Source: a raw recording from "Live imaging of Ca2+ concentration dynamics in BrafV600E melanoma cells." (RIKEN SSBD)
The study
The authors ask what triggers Ca2+ transients in mouse tumour cells, used as a proxy for prostaglandin E2 secretion. The archive holds intravital, cultured-cell and whole-mouse movies.

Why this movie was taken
It is one of a series in which parental or Tbxa2r-knockout cells in six dishes were filmed in sequence as medium, then thromboxane receptor agonists, were added. Here, serum-starved BrafV600E mouse melanoma cells lacking the thromboxane A2 receptor express GCaMP6s (brighter when cytosolic Ca2+ rises) and receive 500 nM I-BOP, an agonist of that receptor. The moment of addition is not recorded (inferred: around the start). Inferred earlier steps: medium only 17, 12 and 8 min before, 100 nM I-BOP 4 min before; no washout is recorded. Wide-field, 40x; 19 frames about 10 s apart (4 s exposure), 0 to 180 s; 0.568 µm per pixel; binned 5 x 5, lightly smoothed. Left: GCaMP6s in grey, fixed contrast. Right: dF/F of the same field, black (0) through red and yellow to white (1 or more). F is each pixel's 20th percentile over the movie, background included; field-wide brightness changes were subtracted. Movement and focus shifts also appear in dF/F; a rise lasting the whole movie does not.

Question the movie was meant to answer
Does cytosolic Ca2+ change in receptor-knockout cells given 500 nM I-BOP, and if so, in which cells and when?

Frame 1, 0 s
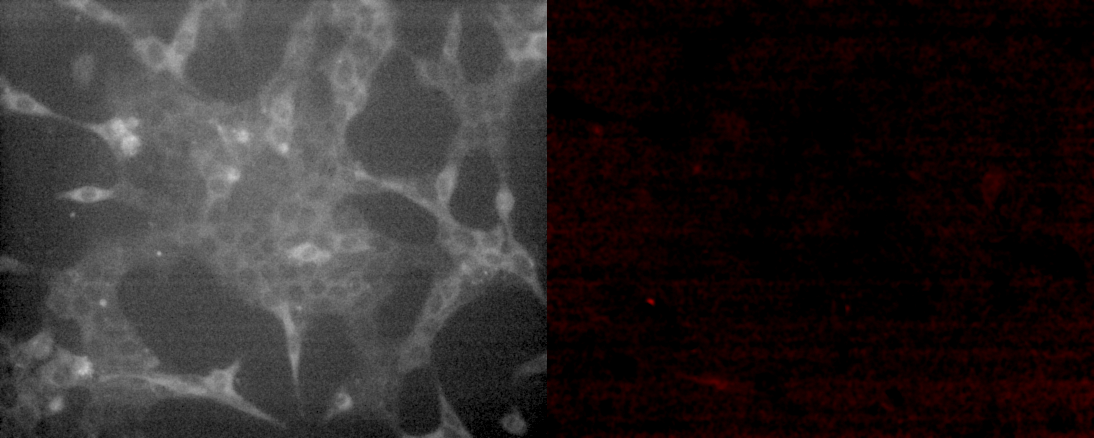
These BrafV600E melanoma cells are at or near a Ca2+ baseline. They form a crowded sheet with strands bridging cell-free gaps, plus some spindle-shaped cells with long processes. GCaMP6s fills the cytoplasm and leaves many nuclei darker. The brightest spindle and rounded cells may express more sensor, be thicker or hold higher resting Ca2+; a single-wavelength sensor cannot separate these.

In cells that have it, the thromboxane receptor typically couples through Gq to phospholipase C. The resulting IP3 releases Ca2+ from the endoplasmic reticulum, often followed by Ca2+ entry across the plasma membrane. Raised Ca2+ can activate cytosolic phospholipase A2, freeing arachidonic acid for prostaglandin E2 synthesis, hence the use of Ca2+ as a proxy. Here the receptor is gone, so 500 nM I-BOP tests specificity: a synchronous response would suggest another target or a disturbance from the addition, while silence would fit dependence on the receptor.

At this moment dF/F is close to zero across the sheet. Only a cell body at a strand junction and a process of a spindle cell rise faintly above it, which could be small Ca2+ elevations or slight movement. A Ca2+ rise sustained throughout the movie would be hidden, so flat dF/F does not prove low Ca2+.

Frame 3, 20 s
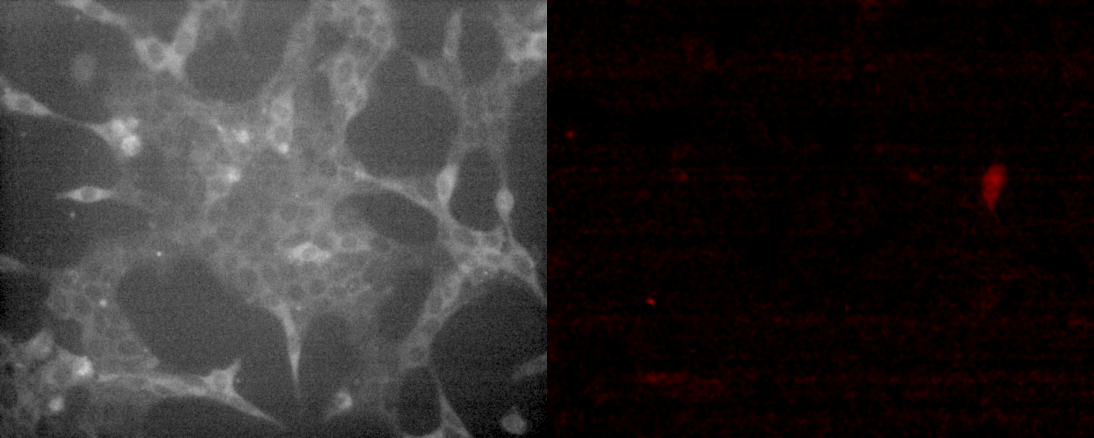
A single cell undergoes a Ca2+ transient while the rest of the sheet stays near baseline. The cell at the strand junction, faintly raised at 0 s, brightens through its whole body by 10 s, in GCaMP6s as well as dF/F, without visibly moving. By 20 s it has partly dimmed. This makes its earlier faint signal more likely the start of a Ca2+ rise than movement.

The signal fills the cell body, as expected if Ca2+ enters the cytosol faster than pumps clear it. The partial fall suggests that clearance is now gaining. The source is unknown: probably IP3-driven release from the endoplasmic reticulum, or entry across the plasma membrane. Without the thromboxane receptor, spontaneous activity, another receptor, or ATP released by disturbance during addition are possible triggers.

No clear transient appears in adjoining cells, so there is no evidence of a spreading wave or a population-wide response to I-BOP so far. The spindle cell's process remains only faintly raised.

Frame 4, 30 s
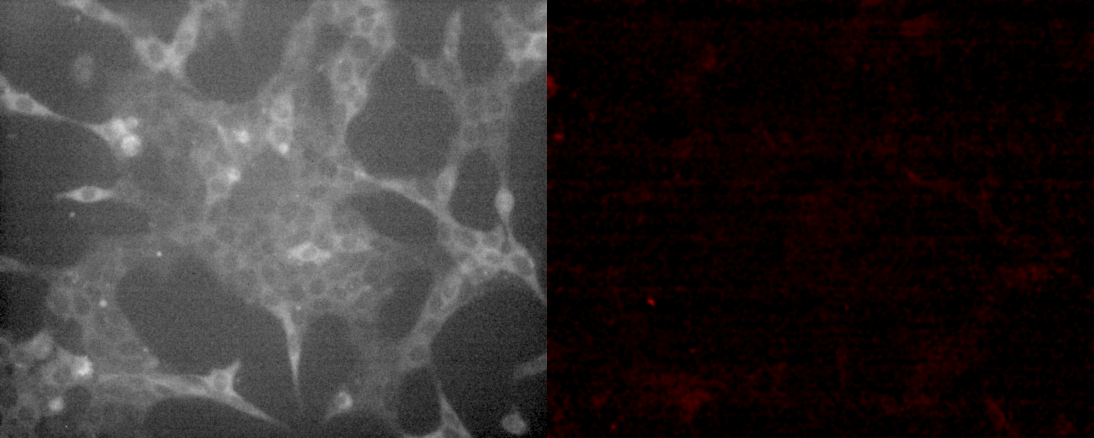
The cell at the strand junction has ended its Ca2+ transient. Its dF/F has fallen from clearly raised at 20 s to nearly background, and its GCaMP6s has dimmed to about the level of neighbouring strand cells while the cell keeps its place and shape. The visible event therefore lasted roughly 20 to 30 s, with its highest sampled value at 10 s.

Ca2+ release or entry has probably stopped, letting pumps return Ca2+ to the endoplasmic reticulum (SERCA) or export it across the plasma membrane (PMCA). GCaMP6s loses Ca2+ at about 1 to 5 per second at room temperature [PMC5138832], so this decline mainly follows cytosolic Ca2+. The lack of a plateau argues against strong sustained Ca2+ entry in this cell.

Neighbouring cells have not taken up the signal. Far from it, a cell at the opposite edge of the field begins to rise weakly, and the strands and sheet carry a faint, diffuse dF/F as the whole field, gaps included, brightens slightly. One brief transient in one cell still looks more like sporadic activity than a population response to I-BOP.

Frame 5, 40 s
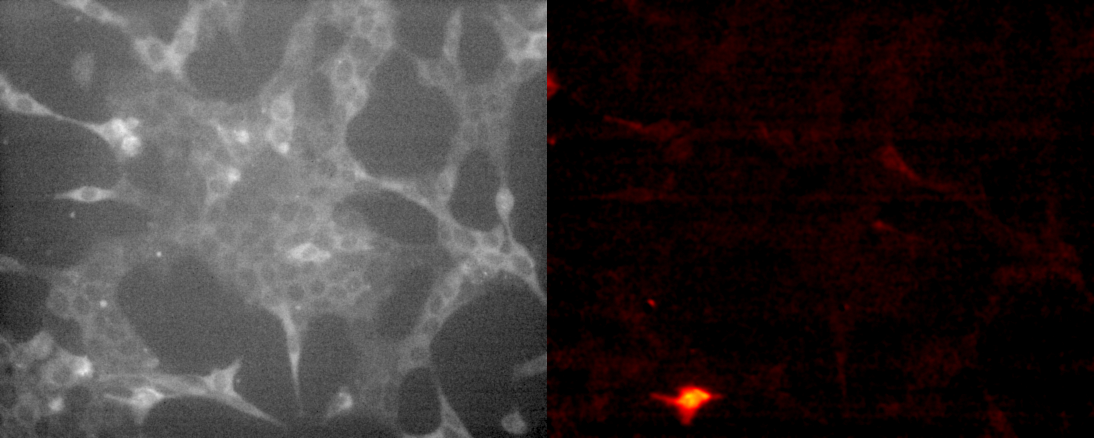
A second strong Ca2+ transient is under way, in a cell within a strand bordering one of the large lower cell-free gaps. It was only faintly above baseline at 30 s. By 40 s its body and short processes stand out sharply in dF/F, and the GCaMP6s image shows the same cell brightening in place, so movement is an unlikely cause. Most of the rise took no more than about 10 s, as expected if Ca2+ release from stores, entry or both outran the pumps. Because F includes background, the true relative change is probably larger than displayed.

Cells touching it stay near baseline, so no wave is visible. Weak dF/F marks a few other strand and spindle cells, clearest in a cell cut by the field's edge. These could be small Ca2+ rises. Cells and cell-free gaps alike are roughly 15% brighter than at the start, so that shared change more likely comes from illumination than from Ca2+.

The two strong transients started about 40 s apart, which fits sporadic firing better than a shared response to I-BOP. Staggered responses through another target remain possible.

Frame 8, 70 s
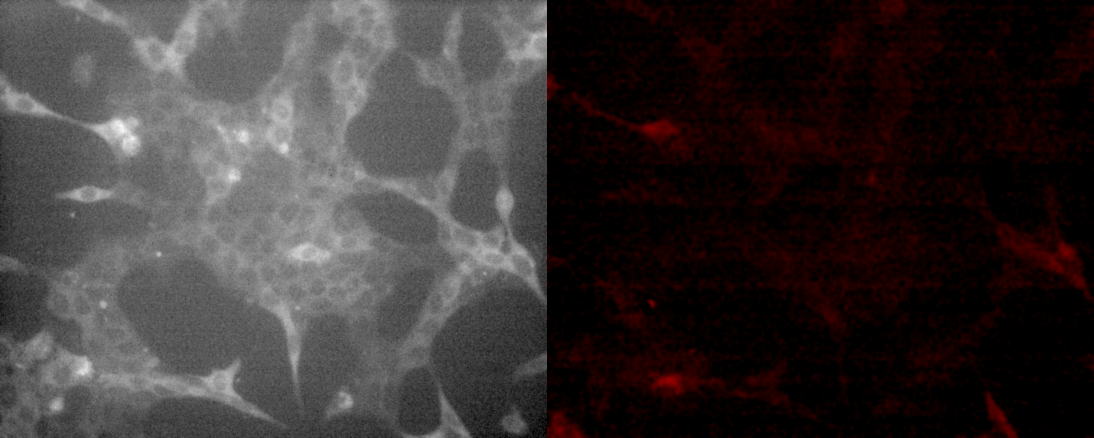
The strand cell has ended its Ca2+ transient. Its dF/F is clearly lower at 50 s and close to the surrounding haze by 60 s, while its GCaMP6s fades to the level of its neighbours without a change in place. With a sharp rise and a fall within about 20 s, it resembles the first transient, so again a brief release or influx was probably cleared by SERCA and PMCA without strong sustained entry.

A neighbour just beside it then rises weakly, faint at 60 s and clearer at 70 s in both dF/F and GCaMP6s, without movement. Its rise overlaps the tail of the first cell's transient and follows that cell's peak by about 30 s, so it could be a delayed, weak response to a signal such as ATP or an independent event.

Elsewhere, a few elongated cells, including one beside a bright rounded cluster, and the strand junction at the sheet's far edge hold weak dF/F for about 30 s. These are probably small, slow Ca2+ rises, though cell shape changes remain possible. Most of the sheet stays near baseline, so there is still no strong population response to I-BOP.

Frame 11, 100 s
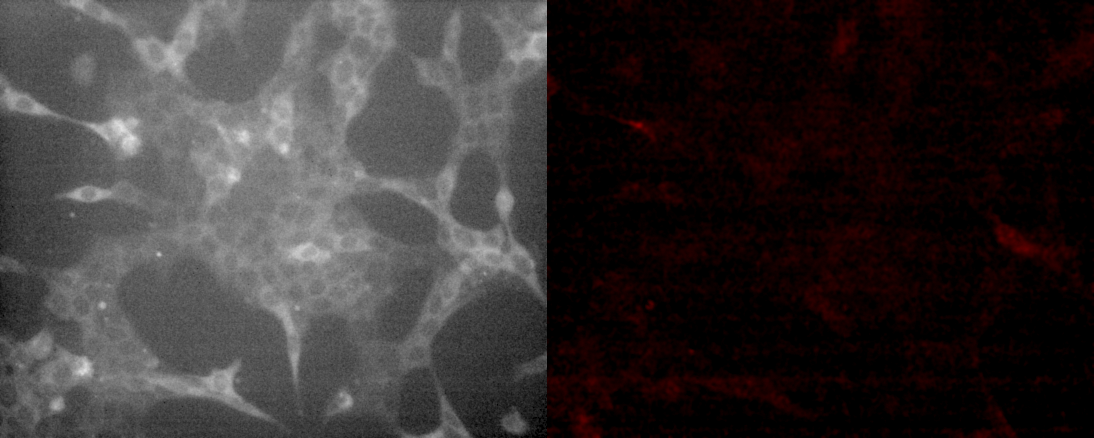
The sheet has grown quieter, and no cell fires a transient as strong as the first two. The clearest activity is at the strand junction at the sheet's far edge. An elongated cell there, already weakly raised at 70 s, peaks modestly at 80 s, then dims over the next 20 s without fully reaching background. Its GCaMP6s brightens slightly along the whole body while the cell stays in place and the field stays in focus, so a small Ca2+ rise is likely, probably a weak release or influx cleared slowly.

The adjoining cell further out was at its brightest before this peak, at about 60 s, and keeps fading through it. One such weak pair cannot establish cell-to-cell signalling.

The patch beside the earlier strand cell fades by 90 s. The elongated cell beside the rounded cluster subsides by 100 s, and the cell at that edge of the field fades too after a brief second rise at 90 s. At 100 s the cell that fired first begins to brighten again, only slightly. Scattered, unsynchronised signals still give no sign of a population response to I-BOP, as expected without its receptor.

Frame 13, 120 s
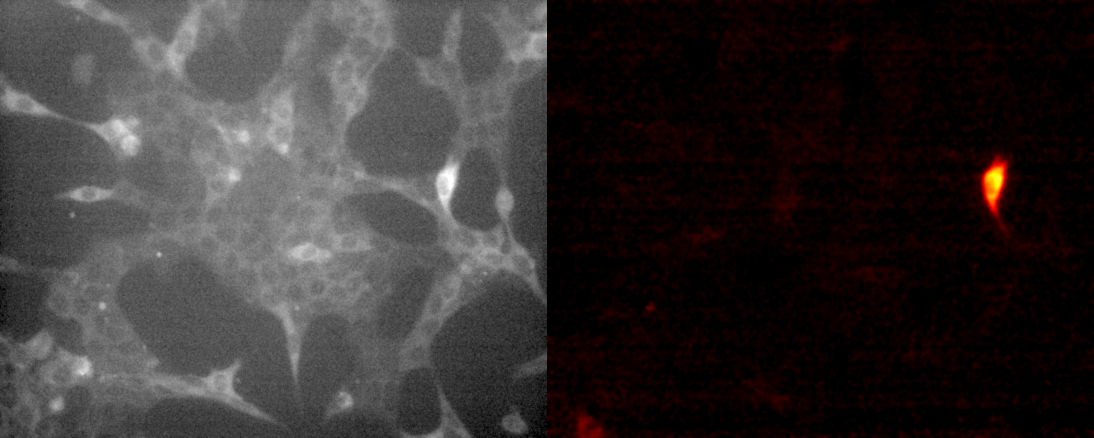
The cell at the strand junction, which fired first in this movie, is having a second and larger Ca2+ transient. This tapered cell on the strand between two cell-free gaps had been quiet since about 30 s. Its GCaMP6s was slightly brighter at 100 s, its dF/F is clearly raised by 110 s and by 120 s it shows the strongest rise so far, at least twice its first peak, without displacement. Ca2+ release or entry therefore probably outpaced the pumps across at least two samples. The return of activity after about 110 s shows that its stores and entry pathways had recovered from the first event.

Its thin process points toward the elongated cell that was weakly active earlier. That neighbour fades to background by 120 s, so any signal passed from it, by ATP or gap junctions, would be weak or slow; coincidence is as likely.

A cell at the sheet's lower edge also rises modestly, far from this one. With most cells silent, repeated firing of one cell this late still suggests sporadic activity rather than a shared I-BOP response.

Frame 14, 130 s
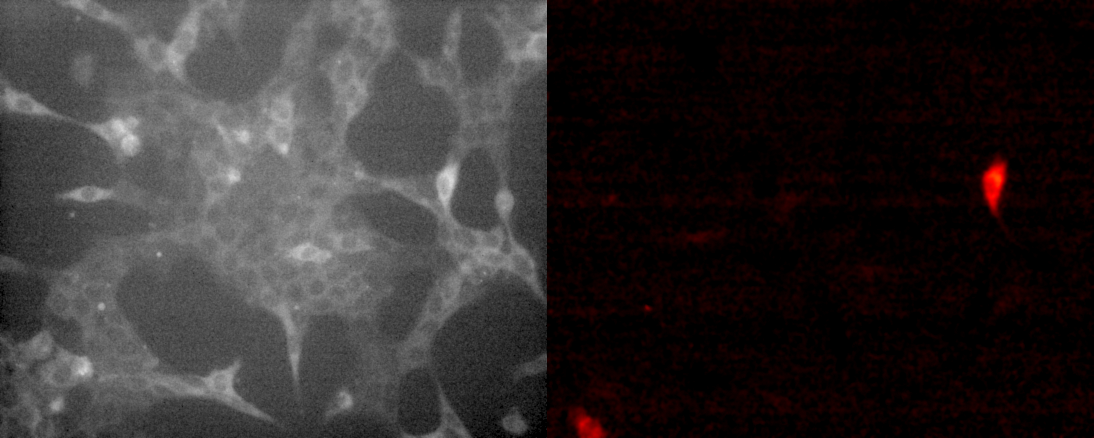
The tapered cell is now clearing its Ca2+: dF/F falls clearly along its whole body and in its thin process, and its GCaMP6s loses more than a quarter of its brightness above the adjacent gap without the cell moving. Removal by SERCA and PMCA has probably overtaken release or entry. The cell remains well above baseline at least 20 s after its rise became clear, and higher than at its first peak. A larger Ca2+ load, slower clearance or some residual entry could explain this.

Meanwhile, the cell at the sheet's lower edge rises further, with stronger dF/F over much of its body. Its GCaMP6s, though dim, brightens in step and in place, so a real Ca2+ rise is likely.

The two cells lie far apart and are in opposite phases, with quiet sheet between them. This again favours independent, sporadic activity over a shared I-BOP response.

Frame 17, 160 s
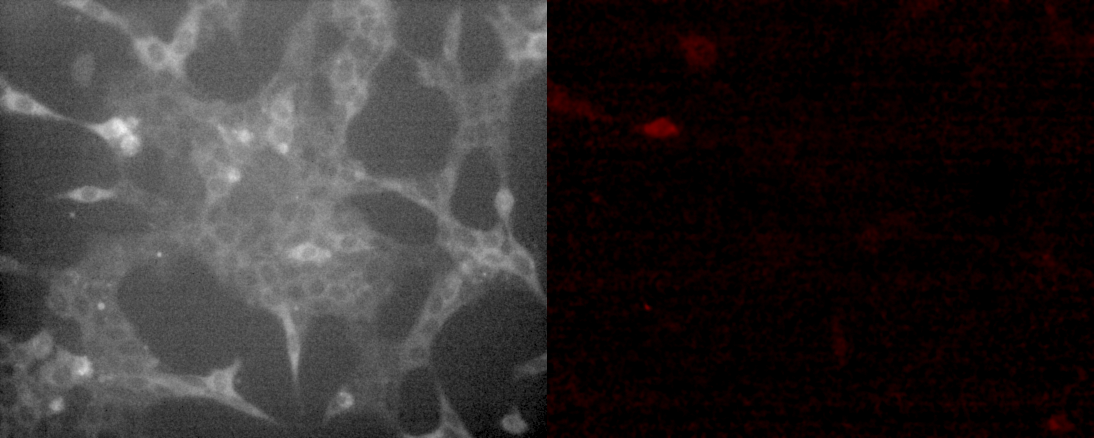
The tapered cell has ended its transient abruptly. It holds clearly raised dF/F at 140 s, then falls to background by 150 s. Ca2+ release or entry probably continued for about 30 s, partly balanced by SERCA and PMCA, until it shut off and the pumps cleared the rest. By 160 s its GCaMP6s is back near the dim level it had between its two transients. It therefore shows no sign of losing its sensor through membrane rupture; the cell simply stands out little from the strand when its Ca2+ is low.

The lower-edge cell fades by 140 s and is quiet by 150 s. The cell beside the bright rounded cluster rises modestly at 150 s and stays raised at 160 s, brightening in GCaMP6s too. It was raised to a similar level around 60 s, so this is a second episode in that cell. Its neighbour along the same strand also rises faintly by 160 s, so Ca2+ signalling between them is possible. Other scattered rises are weak, and most cells stay near baseline, so activity still looks sporadic rather than a shared I-BOP response.

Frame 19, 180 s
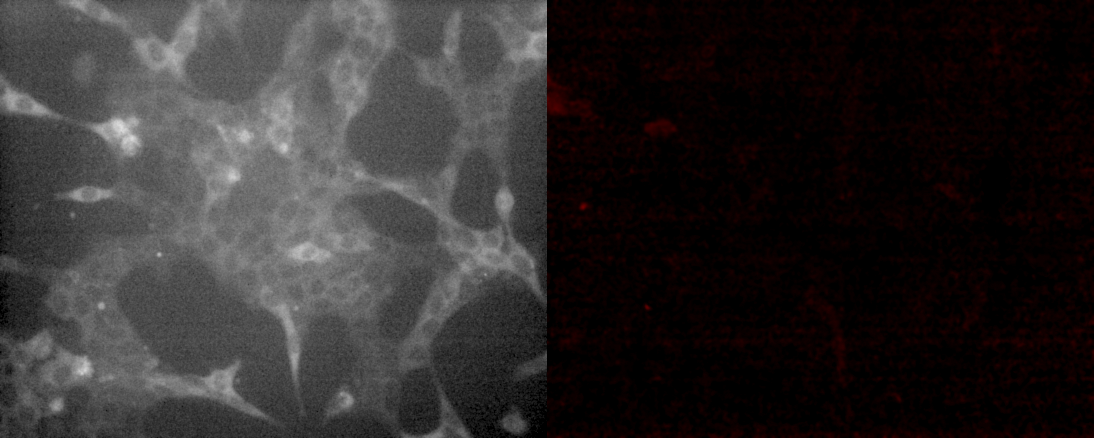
The last clear Ca2+ rise is subsiding, and the sheet ends close to baseline. The cell beside the bright rounded cluster holds its modest dF/F through 170 s, then dims clearly by 180 s, so it stayed raised for at least 20 s; pumps have probably overtaken a small release or influx. Its strand neighbour strengthens at 170 s and partly fades by 180 s. GCaMP6s brightens modestly in both cells, with no shift of the field, so small Ca2+ rises are more likely than a pull on the strand. The lag of about 10 s would suit a signal passed by ATP or gap junctions, but one pair cannot show this. The lower spindle cell's rise at 170 s, along its process, is too faint to interpret.

Over 180 s, only two cells fired strongly, one of them twice, while most stayed silent. This fits sporadic, receptor-independent activity and no visible population response to 500 nM I-BOP. However, a sustained or field-wide rise would be hidden, and only parental cells given the same dose can show whether the receptor's loss explains the silence.

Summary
In these melanoma cells lacking the thromboxane receptor, cytosolic Ca2+ rises briefly when release from stores or entry outpaces the SERCA and PMCA pumps. Most of the sheet stayed near baseline for 180 s. A tapered cell at a strand junction between two gaps fired first, peaking at 10 s and near baseline by 30 s. A strand cell bordering a lower gap was strongly raised at 40 s and close to baseline by 60 s. The tapered cell then fired again, more strongly and for longer: slightly brighter at 100 s, clearly raised from 110 to 140 s with its peak at 120 s, and at background by 150 s. A cell at the lower edge rose more modestly at 120 s, peaked at 130 s and was quiet by 150 s. That makes four clear transients in three cells. Weaker rises were scattered: a neighbour of the strand cell at 70 s, an elongated cell at the far edge at 80 s, and a cell beside the bright rounded cluster around 60 s and again at 150 to 170 s. The sheet ended near baseline.

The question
Yes, Ca2+ changes, but only in a few cells: strongly in the tapered cell (about 0 to 20 s and 110 to 140 s) and the strand cell (40 to 50 s), moderately in the lower-edge cell (120 to 140 s). The frames at 30, 100 and 180 s show no strong transient, while 130 s shows two distant active cells amid quiet sheet. No population-wide transient followed I-BOP.

The movie clearly shows which cells flashed, but answers only partly whether I-BOP caused it. Isolated, unsynchronised rises also occur in two other knockout dishes given 500 nM I-BOP and in parental cells before any addition, so they need no agonist. Still, the addition time is inferred, earlier responses could have been missed, a sustained rise would be hidden, and the 100 nM dose may have altered responsiveness. Cells and gaps brightened together by roughly 15% between 0 and 40 to 80 s, then dimmed. Illumination is the likelier cause, but a small uniform Ca2+ rise in the cells would be removed with it. Parental cells given 500 nM I-BOP are needed to show that the dose works.

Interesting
1. Some cells fire repeatedly at similar intervals: the tapered cell peaks at 10 and 120 s, and the cell beside the rounded cluster, weakly, at about 60 and 160 s. A slow intrinsic cycle of store release and refilling could set such a pace, and the tapered cell's second event is at least twice the first. Low confidence, with two events per cell. Test by filming medium-only dishes for 20 min or more, then blocking phospholipase C, SERCA or external Ca2+ entry.

2. Weak rises sometimes follow activity in a neighbour: the cell beside the strand cell peaks about 30 s after it, and the tapered cell fires again after an elongated cell near its process was weakly active from about 50 to 110 s. ATP or gap-junction signalling could link them, but the delays are long and coincidence is as likely. Low confidence. Test by repeating with apyrase or gap-junction blockers, or by stimulating one cell with caged IP3.

3. Two of the three clearly firing cells lie on strands beside cell-free gaps, while the crowded interior stays quiet. Tension or fewer contacts might favour Ca2+ entry or release, though strand cells may simply be easier to resolve. Low confidence, with so few cells. Test by mapping many medium-only fields and blocking Piezo1, or removing external Ca2+.

